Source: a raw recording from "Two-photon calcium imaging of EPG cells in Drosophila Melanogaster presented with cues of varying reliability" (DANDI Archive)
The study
The authors image EPG (compass) neurons in head-fixed Drosophila walking on an air-supported ball, with a visual stripe and/or wind as direction cues, to ask how cue reliability shapes the head-direction signal and how cues are combined and learned.

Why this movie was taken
It is one of many recordings across flies and cue conditions. Here a bright stripe is the only cue, in closed loop (it moves with the fly's own turns), before a block pairing stripe and wind. Adult female, fly 31, 60D05/GCaMP7f; GCaMP7f brightens with calcium. The protocerebral bridge runs across the frame; each half maps the full circle of directions. Top: fluorescence, mean of 12 planes. Bottom: same view, rise above each pixel's 20th percentile; leftover brain movement also shows there. 183 frames, 0 to 59.47 s, about 0.33 s apart, each averaging 3 volumes; rotated, motion-corrected, smoothed, fixed contrast. Scale not recorded. The clip is the stretch with most turning of three random ones. Cumulative ball heading: 0 to 369 degrees by 21 s, 335 to 394 until 30 s, 400 to 432 from 31.5 to 48 s, then 668 by 58.5 s.

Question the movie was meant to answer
How is EPG activity distributed along the bridge over time, and does it relate to the fly's heading?

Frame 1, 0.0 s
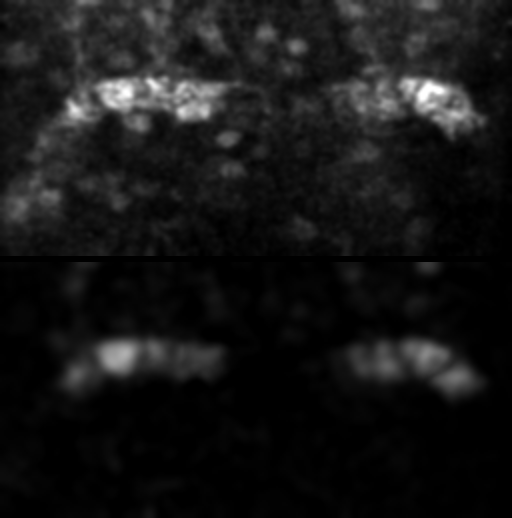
EPG neurons carry the fly's compass signal. Each one has dendrites in a wedge of the ellipsoid body and sends an axon to one glomerulus of the protocerebral bridge, so the full circle of directions is laid out twice, once per half. From other work, recurrent excitation and broad inhibition, partly through Delta7 neurons in the bridge, hold activity in one bump on the ring, seen as one peak in each half of the bridge. PEN neurons push the bump around as the fly turns, and visual ring neurons anchor it to cues through plastic inhibitory synapses. Here the stripe is the only cue, so the test is whether the peaks move with turning and hold still when heading holds.

At the start, EPG axons are active in both halves but unevenly. On one side, GCaMP7f calcium is highest in an outer glomerulus, with weaker signal in its neighbours; on the other it is spread across the outer glomeruli with a dimmer medial shoulder. This fits a broad bump with a copy in each half. The dark midline probably reflects inactive medial glomeruli or ones poorly captured by these planes. Raw brightness also reflects axon density and expression, so the baseline-subtracted view is the better guide. The offset between bump and heading is arbitrary, so one frame cannot test tracking.

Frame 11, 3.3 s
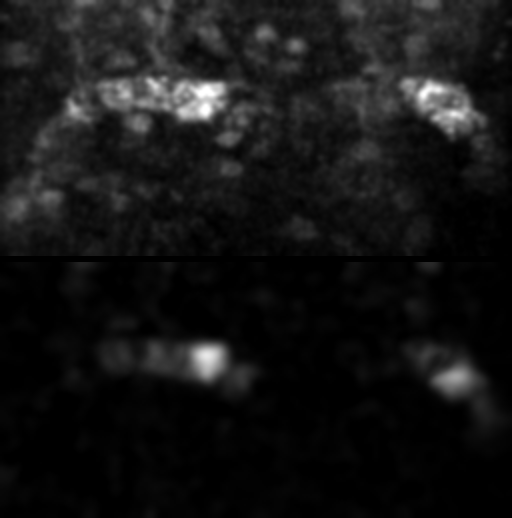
The compass bump is moving along the bridge. In the half where an outer glomerulus led, EPG calcium moves slightly outward, peaking near 1.6 s, then reverses. The outer glomerulus fades while a medial one brightens, and by 3.3 s the medial one dominates. The other half makes the matching moves: its medial glomeruli brighten near 1.6 s, then go quiet, leaving the lateral end most active. Both peaks thus travel the same way along the bridge, toward the midline in one half and away from it in the other, as expected for two copies of one ring. Brain movement would not redistribute activity between glomeruli like this.

In the first half, two peaks coexist around 2.6 s with a dimmer glomerulus between. That glomerulus rests as bright as its neighbours but has a smaller calcium range, and it is then near the top of that range while the flanking two are only part-way up theirs. One broad bump centred between the apparent peaks is the likelier reading.

Heading rises 56 degrees by 1.5 s and another 28 by 3.0 s. PEN input could drive the first outward shift. The reversal, about one and a half glomeruli, comes while sampled turning keeps its sign, so it may be drift, a correction toward the stripe, or a brief counter-turn between samples.

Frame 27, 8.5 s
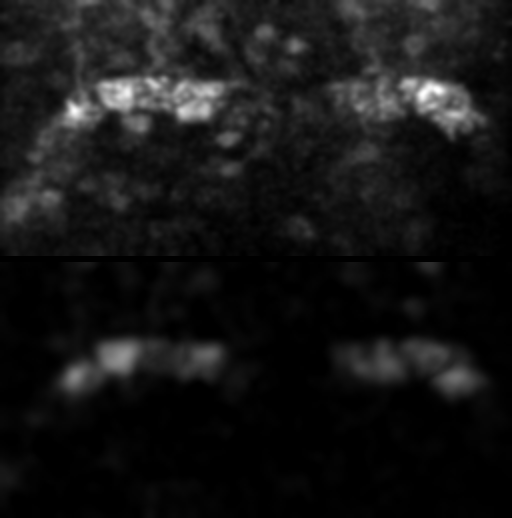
The compass bump goes a little further in its earlier direction, then turns back. By 4.9 s it is strong: EPG calcium is concentrated in the medial glomerulus and spreads to its neighbour nearer the midline, while the other half's activity extends past its lateral end. That midline-side neighbour can therefore be active and imaged, so at least part of the earlier dark zone was quiet EPG axons. From 5.9 s both copies reverse. Outer glomeruli regain calcium in the first half and medial ones in the other, as the old peaks fade.

From about 7 s to 8.5 s the bump is broad and dimmer. Two peaks persist in the first half for over two seconds, but the glomerulus between them, whose calcium range is small, is then high in its own range and the other half is active more continuously. This fits a single wide bump sitting across the in-between glomerulus better than a split one.

Heading barely changes from 3.0 to 4.5 s, rises 44 degrees by 6.0 s and holds until 7.5 s. The reversal therefore coincides with renewed turning in the same direction as before, not with a counter-turn. PEN-relayed turning can explain this return, but the preceding move toward the medial site, made while heading was almost still, looks like drift or a pull from the stripe.

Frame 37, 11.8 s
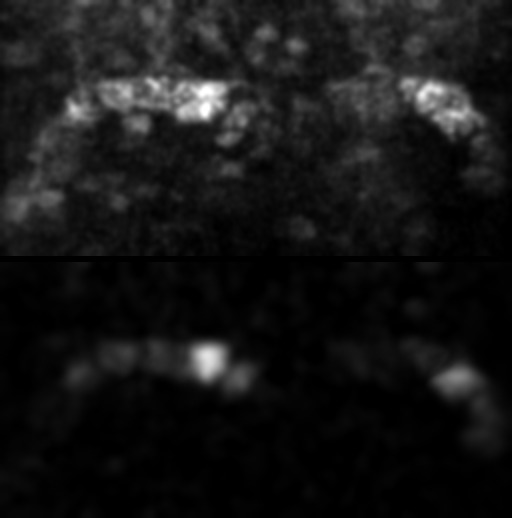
The compass bump holds near the outer site until about 9.8 s, loses its focus, then re-forms close to where it was at 4.9 s. From 10.1 s the strong outer signal weakens. At 10.5 s EPG calcium is low and spread along nearly the whole bridge, reaching one glomerulus further out in the first half and weakly toward the midline, while the medial glomerulus is still active. By 11.4 s the medial glomerulus has brightened sharply with its midline-side neighbour as the outer ones fade, and by 11.8 s it clearly leads. The other half goes quiet medially and is left with its lateral end, so both copies move together.

The glomerulus in between drops during this transfer. A broad bump centred on it would raise it, so this passage, unlike the earlier wide patterns, looks like a real brief division or jump. Competition through broad inhibition between two active sites would produce that; so would a quick swing out and back averaged within single frames.

Heading gains 25 degrees by 10.5 s and loses 21 by 12.0 s. The sign of that counter-turn matches the final shift, which PEN neurons could have started, but the bump moves about 50 degrees or more, so turning seen at this sampling does not explain its size.

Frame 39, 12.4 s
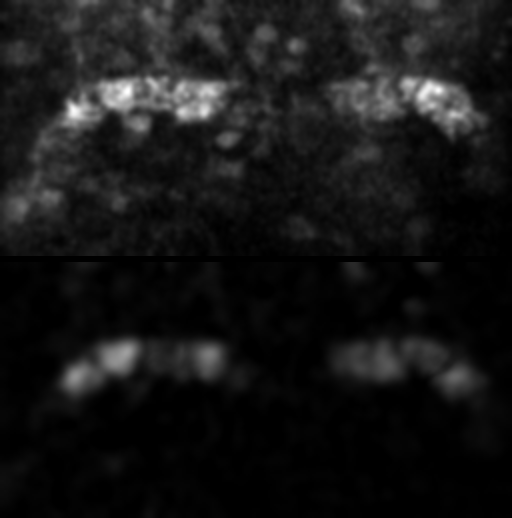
The EPG bump gives up the site it had just taken and shifts back toward its earlier position in about 0.6 s, a move of roughly one glomerulus. In the first half, the medial glomerulus's midline-side neighbour loses calcium first. By 12.1 s the medial glomerulus is dimming while two outer ones rise, and by 12.4 s the inner of these exceeds it. The other half follows: its medial glomeruli brighten mostly in the last step, while its lateral end weakens but stays active.

Because the midline-side neighbour fades rather than brightens, wrap-around through the medial end is unlikely. The glomerulus between the two sites looks dim, but it is close to the top of its small calcium range throughout, so the bump most likely comes to rest across it, with its two flanks visible as separate peaks. That fits movement through neighbours better than an exchange of dominance between distant sites, although the bump here is wider than it was at the start.

Heading stands at 159 degrees at 12.0 s and 183 at 13.5 s, so the fly has turned back after its small counter-turn. The shift has the matching sign, and PEN neurons probably relayed it, but it is larger and quicker than the sampled turn unless most of that turn fell inside these frames.

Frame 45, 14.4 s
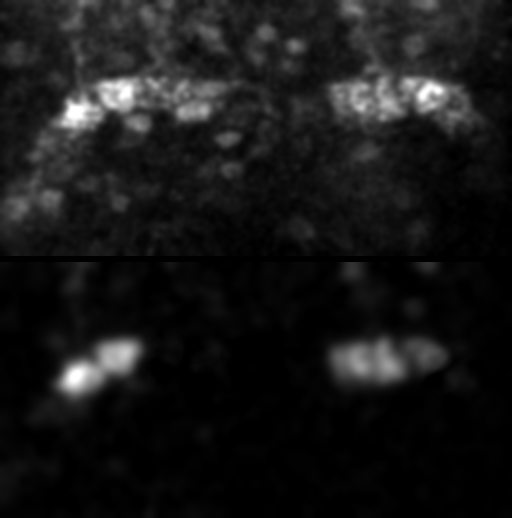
The EPG network holds a broad pattern for about 1.3 s, then moves it outward into one strong bump. Until 13.7 s, two outer glomeruli and the medial glomerulus of the first half stay active together, with the low-range glomerulus between them high in its own range and the other half active along most of its length. By 14.1 s the medial glomerulus is fading, and by 14.4 s it shows almost no rise above baseline, while the outermost active glomerulus brightens to rival or overtake its inner neighbour. The other half's medial glomeruli brighten as its lateral end goes quiet, so both copies shift the same way along the bridge.

The bump's centre moves about one glomerulus in 0.7 s and its profile narrows. Heading climbs from 183 degrees at 13.5 s to 242 at 15.0 s, the fastest turning so far, so PEN neurons relaying this turn are the probable cause. Clearing of the trailing medial side fits broad inhibition acting behind a moving peak. In other flies EPG bump amplitude rises with turning speed (PMC5440168), which fits the stronger signal here.

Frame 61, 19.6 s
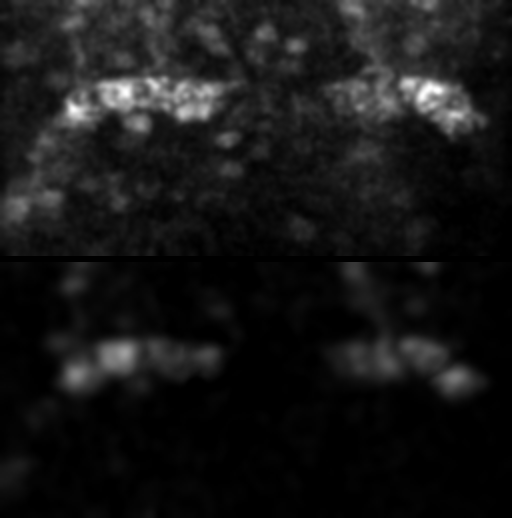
The EPG network keeps a strong, narrow bump at the outer site for about 3.5 s, then lets it slip back and weaken. From 15.0 to 16.0 s the bump leans slightly further the way it last moved: calcium extends just beyond the outermost active glomerulus in the first half and concentrates medially in the other. By 18.0 s it has come back. From then to 19.6 s the outermost glomerulus dims, its inner neighbour takes the lead, and a weak rise runs through to the medial glomerulus. In the other half the medial glomeruli fade as the lateral end lights up, so both copies again shift together.

This shift is slower than the earlier ones, and the glomerulus in between rises in sequence, so the bump travels through neighbours.

The fly does not hold its heading here. It turns on in the same direction, from 242 degrees at 15.0 s to 328 at 19.5 s, while the bump first stands still and then slides about one glomerulus the other way. Neither stripe anchoring nor integration of turning predicts that, so the compass is losing its registration with the ball. Weak PEN drive at this modest rate, about 19 degrees per second, or a pull toward a preferred direction or an older stripe mapping, could cause it; the movie cannot separate these.

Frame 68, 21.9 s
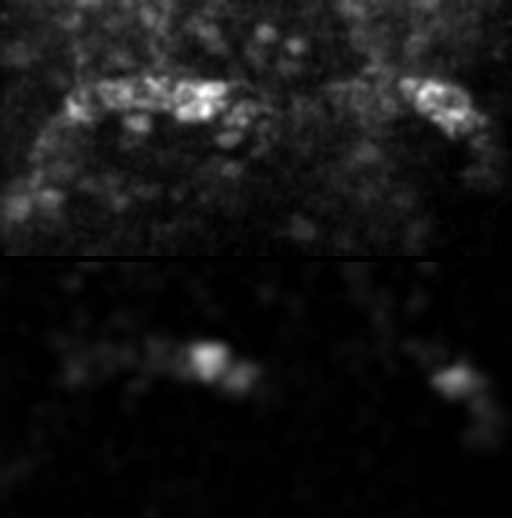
The EPG bump first pulls back to the outer site, then travels to the medial site. By 20.3 s the outermost active glomerulus of the first half brightens and the weak medial rise nearly disappears, while the other half strengthens medially. That matches the direction expected from the fly's turning, which adds 41 degrees between 19.5 and 21.0 s.

By 20.9 s the medial glomerulus has regained calcium alongside the fading outer pair. By 21.9 s it dominates with its midline-side neighbour, and the other half is active only at and beyond its lateral end. The glomerulus in between looks dim, but it climbs as the outer pair fades and from 20.9 to 21.6 s stands highest of the first half relative to its own small range. The bump therefore passes through it over about a second; no exchange of dominance between distant sites is needed.

Heading turns back by 24 degrees between 21.0 and 22.5 s, which has the right sign, so PEN neurons may have helped. But the bump moves about two glomeruli, roughly three times the sampled turn, and starts before 21.0 s. Part of the move is thus a slip or a reset relative to heading.

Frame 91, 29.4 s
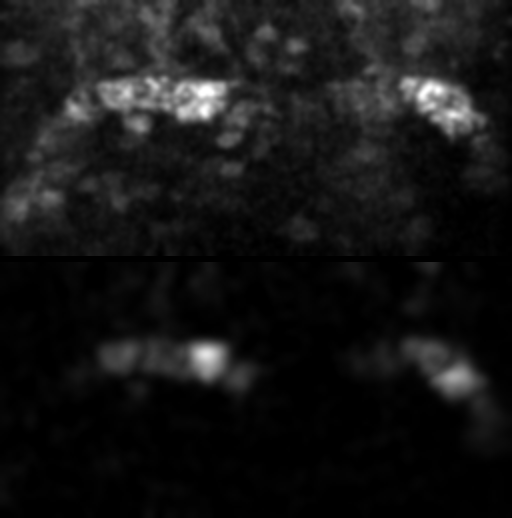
The EPG bump keeps the medial site as its home and makes two excursions from it, both in the direction of the fly's turns. Through 24.5 s the medial glomerulus leads its midline-side neighbour, with the other half active at its lateral end. At 25.5 s the bump leans further that way, with calcium stronger in the neighbour and past the other half's lateral end; heading has just fallen 28 degrees, from 363 to 335.

The bump then comes back. From 27.4 to 28.4 s an outer glomerulus matches or slightly exceeds the medial one and the midline-side neighbour is nearly quiet, while the other half gains medial activity; heading has risen 25 degrees by 28.5 s. The low-range glomerulus between the two peaks is then at the top of its range and the profile is no wider than before, so this is one bump centred between them rather than the outer site re-emerging. By 29.1 s the medial site leads again, although heading is not lower at the next sample.

Neighbouring EPG glomeruli represent headings about 45 degrees apart. The lean and the return are about 30 and 75 degrees, larger than the sampled turns of 28 and 25. PEN-relayed turning therefore explains the signs better than the sizes, and the last return probably reflects a pull back to the anchored site.

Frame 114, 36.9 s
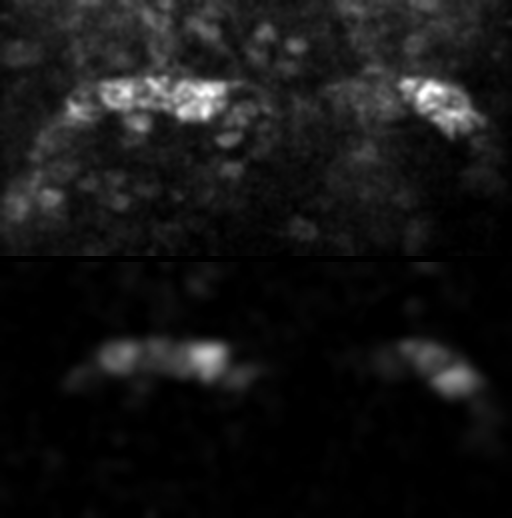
The EPG bump moves off the medial site and back, twice. From 29.7 to 30.7 s an outer glomerulus matches or exceeds the medial one, with the low-range glomerulus between them at the top of its range, so the bump is centred there. Heading rises 34 degrees between 28.5 and 30.0 s, and PEN neurons could have carried the bump this way. By 31.0 s it is returning, and the medial site leads again by 32.0 s, even though heading has risen another 20 degrees. From there to 35.6 s the outer glomeruli fall silent while the midline-side neighbour gains calcium. The other half loses medial activity and extends past its lateral end, so both copies lean the same way. By 36.9 s both have shifted back out by about one glomerulus.

Sampled heading stays within 5 degrees from 31.5 to 36.0 s, so the roughly steady peak fits stripe anchoring or recurrent excitation holding the bump. The slow lean, close to a glomerulus, is not explained by turning and looks like drift. The quicker excursion at 36.9 s could be drift too, or a small turn out and back that falls between heading samples.

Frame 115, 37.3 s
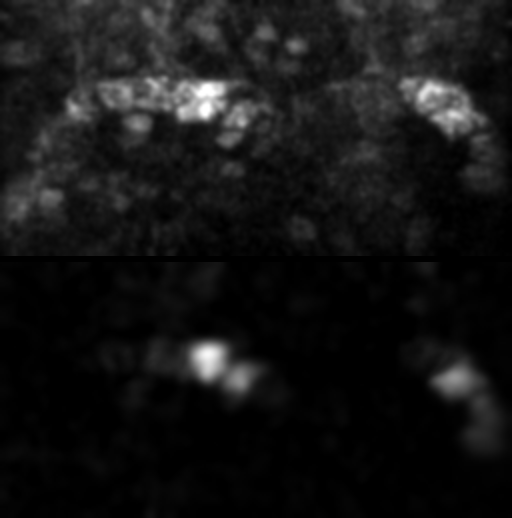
The EPG bump snaps back to the medial site within a single frame, about 0.33 s. In the first half, the outer glomerulus loses most of its calcium rise and the in-between glomerulus dims, while the medial glomerulus brightens and its midline-side neighbour joins in. The other half loses medial activity and gains it beyond its lateral end. Nearby cell bodies stay in place, so brain movement is an unlikely cause.

Although the first half looks as if broad activity has collapsed into a narrow peak, most of the change is position. The in-between glomerulus has a small calcium range, so a bump centred near it looks wide and weak. Scaled to each glomerulus's own range, the bump keeps much the same width and both copies move by about 35 degrees, under one glomerulus.

Heading is 410 degrees at 36.0 s and 400 at 37.5 s. That decrease has the right sign but is too small, so either the compass slipped back to its anchored direction, helped by recurrent excitation and by broad inhibition clearing the trailing side, or the fly finished a brief out-and-back turn that the heading samples miss.

The outer signal's near disappearance in one frame shows that GCaMP7f can clear quickly here, so slow decay is not needed to explain activity at several glomeruli.

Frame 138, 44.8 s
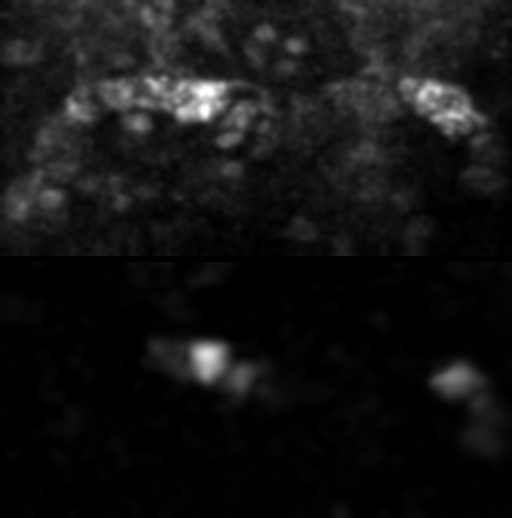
The EPG network keeps its bump in place for about 7.5 s. The medial glomerulus has the largest calcium rise throughout and the outer glomeruli stay quiet, as expected with heading confined to 32 degrees.

Within that state the bump leans slowly. Between 39.2 and 39.9 s calcium in the midline-side neighbour is strongest and reaches weakly beyond it. By 43.5 s that neighbour has weakened, and by 44.8 s the in-between glomerulus rises faintly. The other half's activity past its lateral end fades too, so both copies ease back together, by about 20 to 40 degrees in all. The lean begins while heading is rising, from 400 degrees at 37.5 s to 432 at 40.5 s, a change that should move the bump the other way. Drift of the bump is therefore a better reading than small turns.

The leading glomeruli of both halves dim between about 41 and 43 s and recover without losing their lead. Nearby cell bodies dim by a similar fraction at the same time, so a small change of focus may contribute, and the dip cannot be read as weaker EPG drive with confidence.

Holding position while heading is nearly steady does not by itself show stripe anchoring: recurrent excitation alone could also hold a bump.

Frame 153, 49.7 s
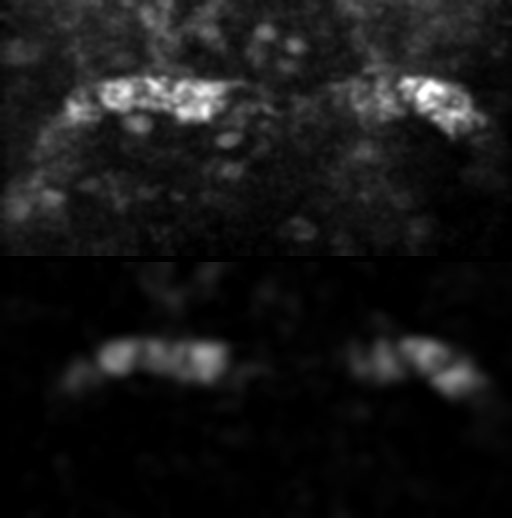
The EPG network holds its bump at the medial site until 49.0 s, then sets it moving. Until then the medial glomerulus leads, dimming around 47.1 s and recovering to a plateau from 48.4 to 49.3 s, with its midline-side neighbour also active. That neighbour is strongest at 48.4 s, a slight lean that follows an 8-degree fall in heading. By 49.7 s it has faded, the medial glomerulus has dimmed, an outer one nearly matches it, and the low-range glomerulus between is at the top of its range. The other half loses activity past its lateral end and gains it medially. Both copies thus travel together, and the bump is now centred between the medial and outer sites.

Heading holds near 412 to 420 degrees to 48.0 s, reaches 454 by 49.5 s and 534 by 51.0 s. The bump leaves within this turn and in the same direction that earlier rises in heading favoured, so PEN-relayed turning is the probable cause. The brightening before departure fits turning onset, since in other flies EPG bump amplitude grows with rotational speed (PMC5440168, PMC9729112), but nearby cell bodies brighten a little too.

The rise of the glomerulus in between shows the bump crossing it, so no exchange of dominance is needed.

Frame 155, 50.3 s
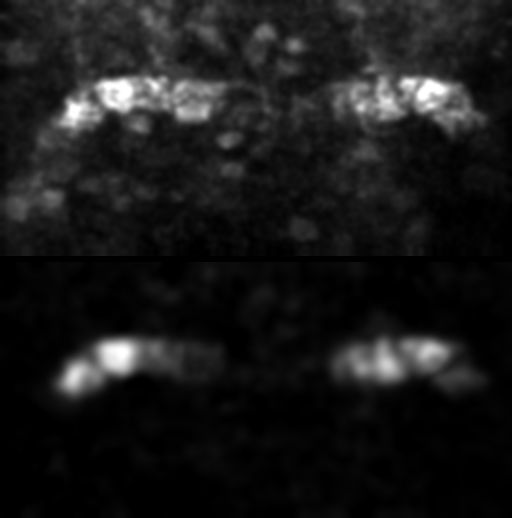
The EPG bump completes its passage to the outer site: the wide pattern at 49.7 s becomes a strong bump there. In the first half, the medial glomerulus loses much of its calcium within one frame and is nearly silent by 50.3 s. Meanwhile the inner of the two outer glomeruli brightens first and the outermost keeps gaining, so activity is still advancing outward. The other half dims at its lateral end while progressively more medial glomeruli join in, so both copies shift together.

This ordered recruitment fits PEN input pushing the bump during the large turn, with broad inhibition clearing the old site. The other half's activity passes through neighbouring glomeruli, and in the first half the in-between glomerulus peaks, relative to its own small range, just before the outer ones take over. Both favour movement around the ring.

The speed fits as well. The bump's centre moves about 35 degrees in these 0.65 s, close to 54 degrees per second, while heading rises 80 degrees between 49.5 and 51.0 s, an average of 53. Here the bump is keeping pace with the fly rather than outrunning it.

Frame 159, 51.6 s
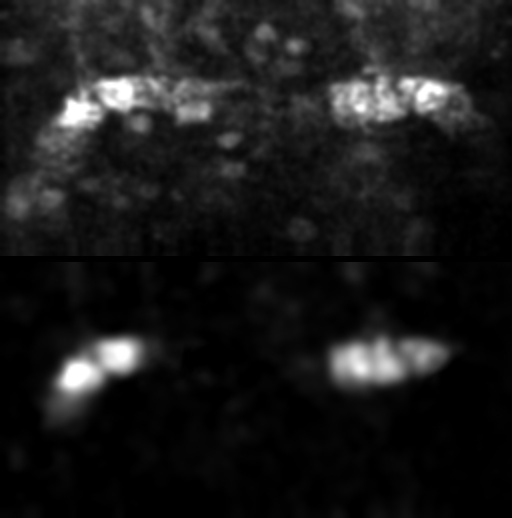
The EPG bump pauses for about a second, then steps on in the same direction. Through 51.3 s the inner of the two outer glomeruli leads the first half, and weak in-between activity changes little. By 51.6 s the outermost glomerulus has nearly caught or overtaken it, calcium reaches just beyond, and the in-between and medial glomeruli are almost silent. The other half's most medial active glomeruli brighten while its lateral end falls silent, so both copies advance together.

The step passes between neighbouring glomeruli, as movement around the ring requires, with broad inhibition clearing the trailing edge. It covers about 22 degrees in one frame. Heading rises 80 degrees from 49.5 to 51.0 s and another 58 by 52.5 s, an average of 13 to 18 degrees per frame, so the step is only a little quicker than the fly's mean turning. Uneven, saccade-like turning relayed by PEN neurons would explain both pause and step without the bump sticking. Heading is sampled too coarsely, every 1.5 s, to show whether the fly itself paused.

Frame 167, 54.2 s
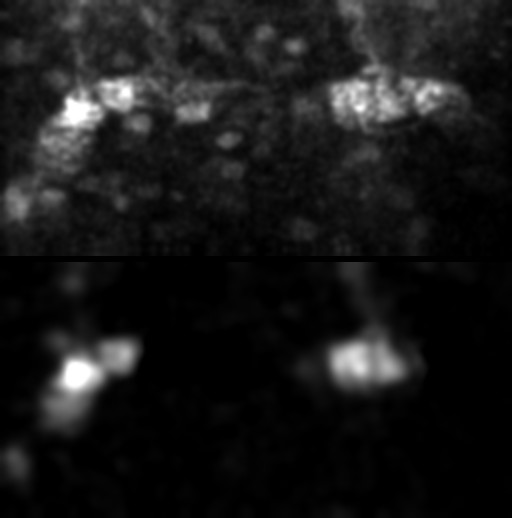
The EPG bump makes a last small advance and then holds almost still. By 52.3 s it has moved about 20 degrees further; over the next two seconds it gains less than 10. In the first half the outermost of the two outer glomeruli stays strongest while its inner neighbour dims steadily. The next glomerulus out brightens by 52.0 s and then levels off, with a brief dip near 53.6 s. The other half's medial glomeruli are strongest around 52.0 to 52.6 s and then ease, as the lateral edge of activity fades by 54.2 s. Both copies lose their trailing edge together, probably as broad inhibition clears behind the peak.

This hold matches the fly: heading is 592 degrees at 52.5 s and 587 at 54.0 s. Advance during turning and stillness when turning stops are what a compass moved by PEN drive, and held by recurrent excitation and perhaps the stripe, should show.

A cell body beyond the first half's lateral end brightens too, mostly after the bump has arrived, as does a thin process leaving the other half. These are probably EPG somata and neurites of the newly recruited directions, with somatic calcium building up slowly, though their identity is not shown.

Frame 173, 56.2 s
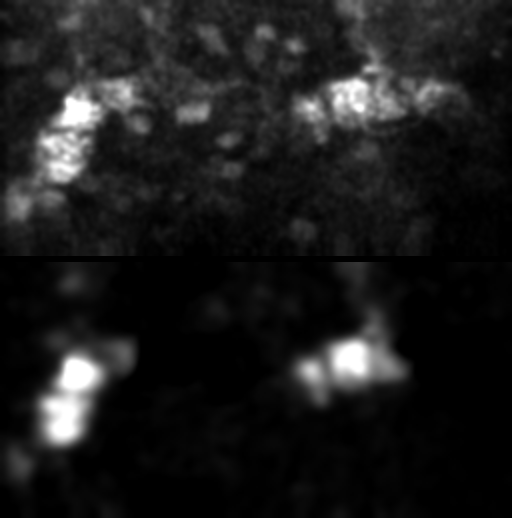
The EPG bump stalls, slips back slightly, then steps on in its earlier direction. After a small gain to 54.9 s, the first half's trailing inner glomerulus has recovered calcium by 55.5 s while the next glomerulus out weakens; the other half's lateral edge faintly returns. Both copies turn forward again at 55.9 s. By 56.2 s the next glomerulus out has brightened enough to rival the leader, as the trailing one fades. In the other half, a glomerulus nearer the midline lights up, so part of that dark midline zone was quiet EPG axons, not missed ones.

The fly's turning has the same pattern. Heading changes by only 12 degrees from 54.0 to 55.5 s, then by 53 to 57.0 s. The step, about 30 degrees in 0.7 s, falls inside that second turn and is of a size PEN-relayed turning can explain, so a bump that sticks and then catches up is not needed. The slip back of about 10 degrees may be a small unsampled counter-turn or drift.

The lateral cell body dims with the slip back and recovers with the step forward, which supports its belonging to EPG neurons of these directions, though its identity remains a guess.

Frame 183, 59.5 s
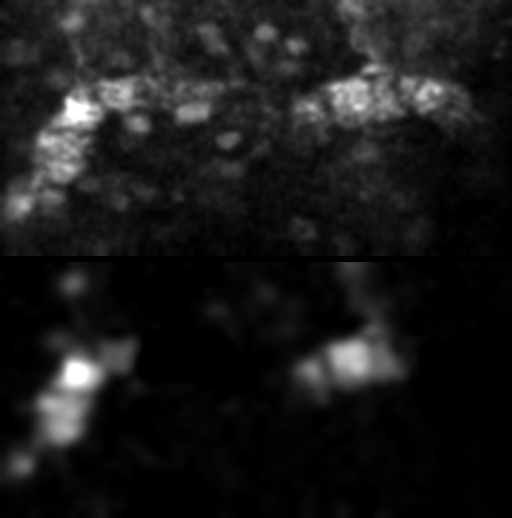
The EPG bump stops advancing, slips back slightly and loses strength, while its main peak stays in place. It remains strong to about 57.2 s. By 58.5 s the next glomerulus out in the first half has lost about half of its calcium, leaving the former leader clearly ahead, and the trailing inner glomerulus rises only briefly near 58.8 s. The other half dims too, including the newly recruited glomerulus nearer the midline, so both copies retract their leading edge, by up to about 20 degrees.

Turning slows over the same time: heading gains 53 degrees from 55.5 to 57.0 s but only 16 by 58.5 s. Falling PEN drive therefore probably explains the end of the advance and, since bump amplitude follows turning speed in other flies (PMC5440168), the weakening. It does not explain the slip back, because heading was still rising slightly.

The lateral cell body goes on brightening to about 57.8 s and stays bright as the recruited glomerulus dims, as expected if somatic calcium is slow to build and clear.

Overall, the bump followed the pauses and bursts of the last turn and mostly held its site from 37.3 to 48 s, as a compass should. Since 48.0 s it has moved roughly 160 to 190 degrees while the fly turned 256, so it falls short of heading even here.

